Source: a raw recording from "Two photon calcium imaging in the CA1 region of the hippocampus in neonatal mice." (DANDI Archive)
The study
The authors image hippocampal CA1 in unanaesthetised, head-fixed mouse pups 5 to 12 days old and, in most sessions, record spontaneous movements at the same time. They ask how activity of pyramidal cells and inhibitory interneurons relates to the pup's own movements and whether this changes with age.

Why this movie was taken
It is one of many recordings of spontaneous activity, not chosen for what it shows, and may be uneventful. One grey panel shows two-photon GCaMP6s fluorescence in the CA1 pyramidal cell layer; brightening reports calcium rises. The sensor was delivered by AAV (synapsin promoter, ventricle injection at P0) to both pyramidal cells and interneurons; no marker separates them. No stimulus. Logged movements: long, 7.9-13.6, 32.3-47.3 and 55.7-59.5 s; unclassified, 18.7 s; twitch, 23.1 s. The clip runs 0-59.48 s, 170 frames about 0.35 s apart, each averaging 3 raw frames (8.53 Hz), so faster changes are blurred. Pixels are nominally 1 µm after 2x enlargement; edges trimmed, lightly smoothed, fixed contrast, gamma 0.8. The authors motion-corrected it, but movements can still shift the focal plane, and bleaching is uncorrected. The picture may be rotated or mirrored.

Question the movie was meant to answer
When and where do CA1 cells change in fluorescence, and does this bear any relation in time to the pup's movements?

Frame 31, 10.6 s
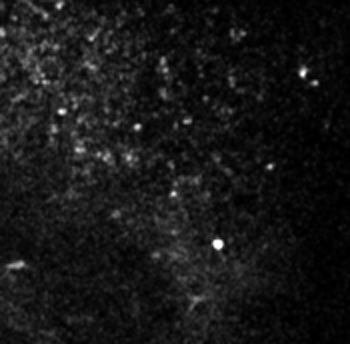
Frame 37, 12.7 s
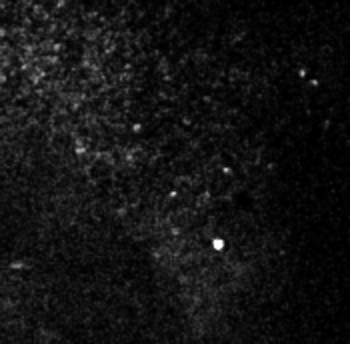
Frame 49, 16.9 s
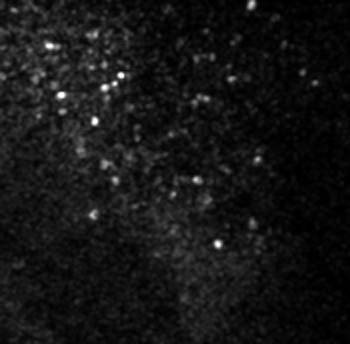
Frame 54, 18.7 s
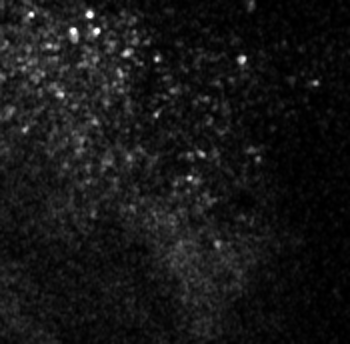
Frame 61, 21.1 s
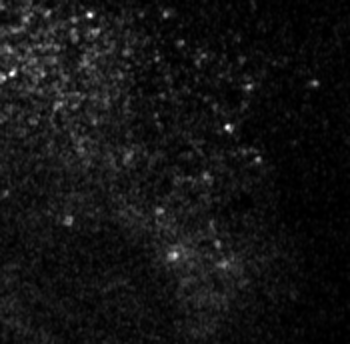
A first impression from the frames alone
The same small set comes on late in both the first and second long movements. Seen: the isolated cell rises at about 9.5-9.9 s and 33.1-33.4 s, 1-2 s after onset. The same inner-edge soma is bright by 10.6 s and 35.5 s, about 2.5-3 s after onset. A peripheral spot appears at about 10.2-10.6 s and near the same place at 35.5 s, but its position differs slightly, so identity is uncertain. In the first movement these cells stay up while most of the layer quietens. Inference: a small movement-following subset, possibly including interneurons, may be recruited in a repeatable order. The third movement does not clearly repeat it within the recorded 3.8 s. A process-bearing cell also appears in both movements, so both may share a focal depth.

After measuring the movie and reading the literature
Two cells repeat after movements; fixed order unproven
In a nine-day-old mouse pup, two of about 267 measured hippocampal sites light up about one to three seconds into each of two long movements, but a fixed group or order of late cells is not shown, and cells staying active during movement are already described in print.

The strong form of the claim is not shown: a fixed set of late cells, in a fixed order, does not survive testing. Interneuron identity is untestable here, and the full session was not available.

What is seen is narrower. Two of 267 measured sites rise in both of the first two long movements. The isolated bright cell reaches half-rise about 1.6 and 0.8 s after onset, and the inner-edge cell 2.7 and 2.9 s. The inner cell fires only twice in the minute, at the same spot to within half a pixel. Both outlast a layer-wide burst that began before movement 1. Against this, the isolated cell was also bright at clip start without a logged movement, the inner cell is silent in the truncated third movement, and the peripheral spot cannot be identified as one cell.

Are there more such cells? Eight sites had onsets 1-4 s into both movements, against 4.1 expected (p=0.09). Seven had lags matching within 0.7 s, against 3.2: identity shuffle p=0.027, but 0.076 with onset number matched and 0.088 against other window pairs. A raw version gave p=0.003, which vanished once onset density was allowed for. Lag order gives rho 0.56, p=0.12, n=9. Neither testable other movie repeats it. Ten planted cells only reached p=0.05-0.09, so a small true set could be missed.

Could it be focus? Late movement 1 looks like the quiet period, not like movement 2, both overall and around each cell; movement 3 looks like movement 2 but the inner cell stays dark. Plane change alone therefore fits poorly, although in movement 2 the background does shift as the isolated cell rises, and the measure is partly contaminated by activity. Frame averaging cannot create these rises; single-plane imaging and display clipping limit what can be said.

A broader fact stands better: 37 of 267 sites follow long movements, against a shift median of 14 and 95% point of 23. This excess appears in 3 of 5 movies, is borderline in one and absent in one. The two cells belong to that group without being special in it.

This is the ground of PMC9363116, which counts movement-associated cells and reports that interneurons stay active after movement when pyramidal cells are suppressed. In adults, early-born GABA cells are recruited throughout locomotion (PMC7486410). What is left as new is a two-cell, two-event timing coincidence, which the full session could test.

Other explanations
1. Coincidence chosen by eye from 267 sites (about 30%). For: set, lag and order statistics above; two events only; isolated cell bright at t=0. Against: both cells individually track movement against time-shifts, uncorrected.
2. Focal displacement as main cause (about 10%). For: in movement 2 the background changes progressively from about 31 to 36 s, as the isolated cell rises and 27 onsets fall in one second; shared dips in several cells, r up to 0.73; peripheral spot changes shape; movement 3 shares the movement-2 background and the isolated cell is also up then. Against: late movement 1 resembles quiet 24-30 s (r 0.80; locally 0.82 and 0.85, near split-half ceilings 0.85-0.96) more than movement 2 (0.67; locally 0.64 and 0.71), yet both cells are on in movement 1 and off in the quiet period. Movement 3 resembles movement 2 (0.76; locally 0.73 and 0.79) with the inner cell dark. This background measure also follows activity and is below its ceiling for movement 3, so it argues against, not excludes, displacement.
3. For the isolated cell alone: long-lasting activity not locked to movement (about 20% for that cell, overlapping with rival 1). A movement before the clip cannot be checked.
4. For order: brighter or faster-rising cells cross threshold first; half-rise timing only partly controls this.

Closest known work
PMC9363116 (opened, passages): nearest. Same dataset; movement-associated cells counted, interneurons active after movement while pyramidal cells become suppressed. Differs: pooled averages, no repeat lag or order for named cells. Left as new: only the 1-3 s repeat of two cells in two events.
PMC7486410 (opened, passages): adult CA1, 9/9 early-born GABA cells recruited in locomotion, mostly for its whole duration. Differs: adult, marked cells, treadmill.
PMC7438055 (opened, passages): DeepCINAC; cell types in pup CA1 differ in calcium dynamics; movement not treated in passages read.
PMC6428725, PMC6850773 (search openings only): adult interneuron calcium during behaviour.

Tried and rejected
- Same-lag test with raw window counts gave 5 two-onset cells vs median 0, p=0.003. Rejected: movement windows simply hold more onsets; normalised p=0.09-0.12 and stratified p=0.08-0.34.
- Hypergeometric p=0.02 for 1-4 s: window chosen after viewing, slow fluctuation ignored.
- Response-vector correlation between movements (1.5-3.8 s): -0.03 (p 0.29) main, -0.12 (p 0.47) rec_15974691, 0.16 (p 0.022) rec_15974685, one of six uncorrected tests; movement 3 vs 1: -0.22, vs 2: 0.13.
- Same-lag in other movies: p 0.17-0.92 (rec_15974691), 0.21-1.0 (rec_15974685).
- My earlier statement that all five rasters show a movement-active subset: withdrawn; rasters were sorted on movement, and the shift test supports 3 of 5 movies, including this one.
- Earlier mean-z>1 count: 1 vs 0, uninformative.
- Averaging and excerpting: averaging 3 raw frames and mild smoothing blur timing by about 0.35 s and cannot create a multi-second rise; display clipping hides the isolated cell's peak; no projection was made (single plane), but a single plane can gain or lose cells by z-motion. Excerpting leaves two full events.
- rec_15974692 and rec_15974687 have one full long onset, so set and order cannot be tested there; rec_15974678 not opened (no movement times).

